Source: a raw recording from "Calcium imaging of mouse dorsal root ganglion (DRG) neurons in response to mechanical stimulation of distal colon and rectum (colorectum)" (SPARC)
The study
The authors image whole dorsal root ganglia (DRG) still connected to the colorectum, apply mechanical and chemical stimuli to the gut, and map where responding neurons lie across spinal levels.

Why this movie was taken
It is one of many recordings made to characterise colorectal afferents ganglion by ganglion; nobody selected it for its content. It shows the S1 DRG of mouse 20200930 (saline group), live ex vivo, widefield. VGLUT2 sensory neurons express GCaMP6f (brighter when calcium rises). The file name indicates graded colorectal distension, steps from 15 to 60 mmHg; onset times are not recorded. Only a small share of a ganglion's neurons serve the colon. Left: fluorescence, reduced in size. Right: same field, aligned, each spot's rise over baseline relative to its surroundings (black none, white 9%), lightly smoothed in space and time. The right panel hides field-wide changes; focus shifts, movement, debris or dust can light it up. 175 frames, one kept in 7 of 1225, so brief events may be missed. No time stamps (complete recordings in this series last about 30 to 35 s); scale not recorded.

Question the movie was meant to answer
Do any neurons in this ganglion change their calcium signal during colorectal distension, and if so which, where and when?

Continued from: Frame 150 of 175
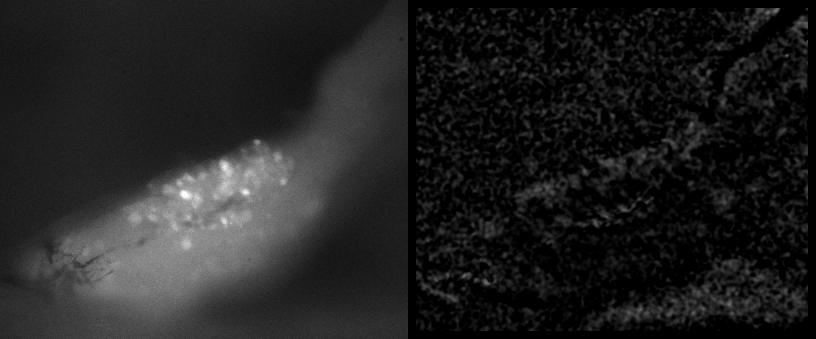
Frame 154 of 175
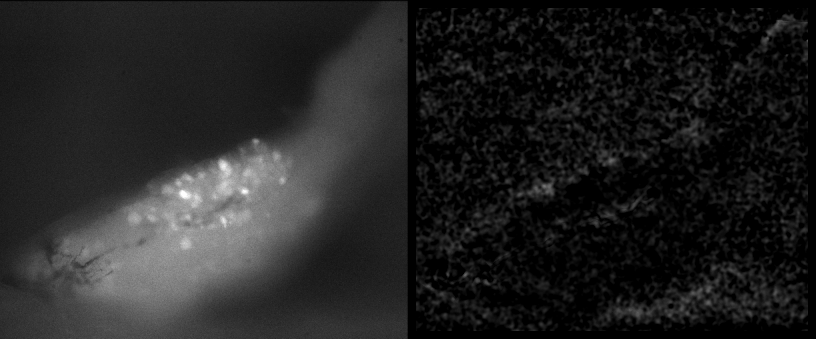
The nerve trunk swings to and fro within roughly two-thirds of a second (estimated from typical recording lengths), and no neuron convincingly switches on. Its displacement is greatest one kept frame into the interval. In the next it lies slightly to the other side, then it shifts back again before returning near rest. The tapered end of the ganglion follows the same sequence by up to about a quarter of a soma's width. Such a quick oscillation fits a jolt or handling of the preparation; it is unlike the abrupt, held displacements of the pressure steps. Axonal calcium would not explain the dark border paired with the rising band.

Over the same frames the whole field brightens by several percent, including the empty bath beside the ganglion. Calcium in neurons could not do this, so illumination, scattered light or something moved in the bath is likelier. The rise map hides such a shared change.

As the trunk recovers, the patch on the exposed flank near the cluster's taper end stands out again, as it does whenever the ganglion rests. It still lies along the margin and fills no distinct soma, though a deeper, out-of-focus neuron cannot be excluded.

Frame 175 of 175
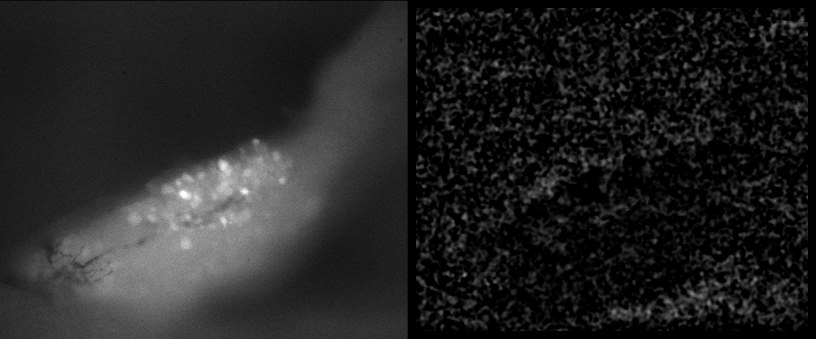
The ganglion gives one last small twitch at the start of this interval and then ends the recording nearly at rest, and no neuron switches on. Over roughly four seconds (estimated from typical recording lengths), the bright somata keep their relative brightness. The last rise on the trunk and the strand lines in the cluster fade as the dark strand toward the taper becomes more continuous, so the tissue is probably still settling.

The exposed-flank patch persists and stretches along the margin beside a depressed part of the cluster. An edge offset explains this better than a firing soma, though a deeper neuron remains possible. The coarser grain in the final frame probably reflects less averaging at the movie's end.

Across the kept frames, the ganglion was displaced four times by growing amounts, for about equal times, which very probably marks four ascending pressure steps. I find no convincing soma response to any of them. S1 held only about 8% of the colorectal afferents recorded from L5 to S1 in related work (PMC6513768), so few may lie in focus here. A discharge may also have been too weak or brief, or hidden by the movement that comes with each step, so this does not show that S1 lacks distension-sensitive neurons.

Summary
Colorectal afferents have their cell bodies in dorsal root ganglia. Distension opens mechanosensitive channels in their gut endings, and spikes that reach the soma admit calcium, which GCaMP6f reports. In this S1 ganglion the bright VGLUT2 somata cluster along one flank and show no convincing calcium transient from start to end.

What changed was the ganglion's position, and it very probably reports the stimulus. The ganglion was pulled away and released four times, at frames 8 to 32, 41 to 65, 74 to 97 and 106 to 130. It was displaced about 1.1, 1.7, 2.4 and 3.2 soma widths, with equal pauses between. Another recording of the same ganglion moves at nearly the same frames. This matches the published series of 15, 30, 45 and 60 mmHg in 5 s steps (PMC6513768). If each step lasted 5 s, they began at about 1.5, 8, 15 and 21 s. The rises in the map followed strands, margins and soma rims and reversed with position, as movement and tilt predict. After the last release the nerve trunk swung to and fro (frames 150 to 155) while the whole field, including empty bath, brightened. That was probably a jolt or handling, not neural activity.

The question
The movie answers this partly. The pressure steps can be placed, but I saw no neuron convincingly change its calcium during any of them, so I can name no responder. Within the held phases (frames 10 to 32, 43 to 64, 77 to 97 and 109 to 129), no soma rose and decayed on its own time course. A brief rise of about 5% in a detected soma should have been visible, and the same measure finds filled somata rising by 7 to 9% in ganglia from other mice. The round patch in the cluster (frames 1 to 74) did not follow the pressure. The best candidate was a soma near the exposed flank that gained up to about 4% in steps 2 to 4. In a recording at another focal depth, the same soma dimmed in the matching steps, so focus explains it better. Three gaps remain: a weak plateau locked to a step cannot be separated from focus, a burst during the jump itself could be masked, and out-of-focus neurons were not tested. Which pressure belongs to which step is inferred from the rising displacement.

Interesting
1. The ganglion's displacement grows almost in proportion to the presumed pressure. The swelling gut probably pulls it through the nerve, and I am fairly sure of the link because of the matched timing. Preparations like this one contain nifedipine, which should suppress smooth-muscle contraction (PMC6513768), so contractions are a poor explanation. Recording pressure with the images, and slackening the nerve, would test it. The pull might also stretch axons directly, so gut and nerve stretch should be separated.

2. The same soma can brighten with distension at one focal depth and dim at another. A graded, step-locked change is therefore not proof of a low-threshold afferent in a moving ganglion. Small somata toward the opposite margin also come into view only at the largest displacement. Volumetric imaging, or a calcium-independent marker in the same cells, would correct for this.

3. Somata differ strongly in brightness. This could reflect indicator level, resting calcium or depth, and I cannot choose among them. A depolarising potassium pulse at the end would show which somata can respond.

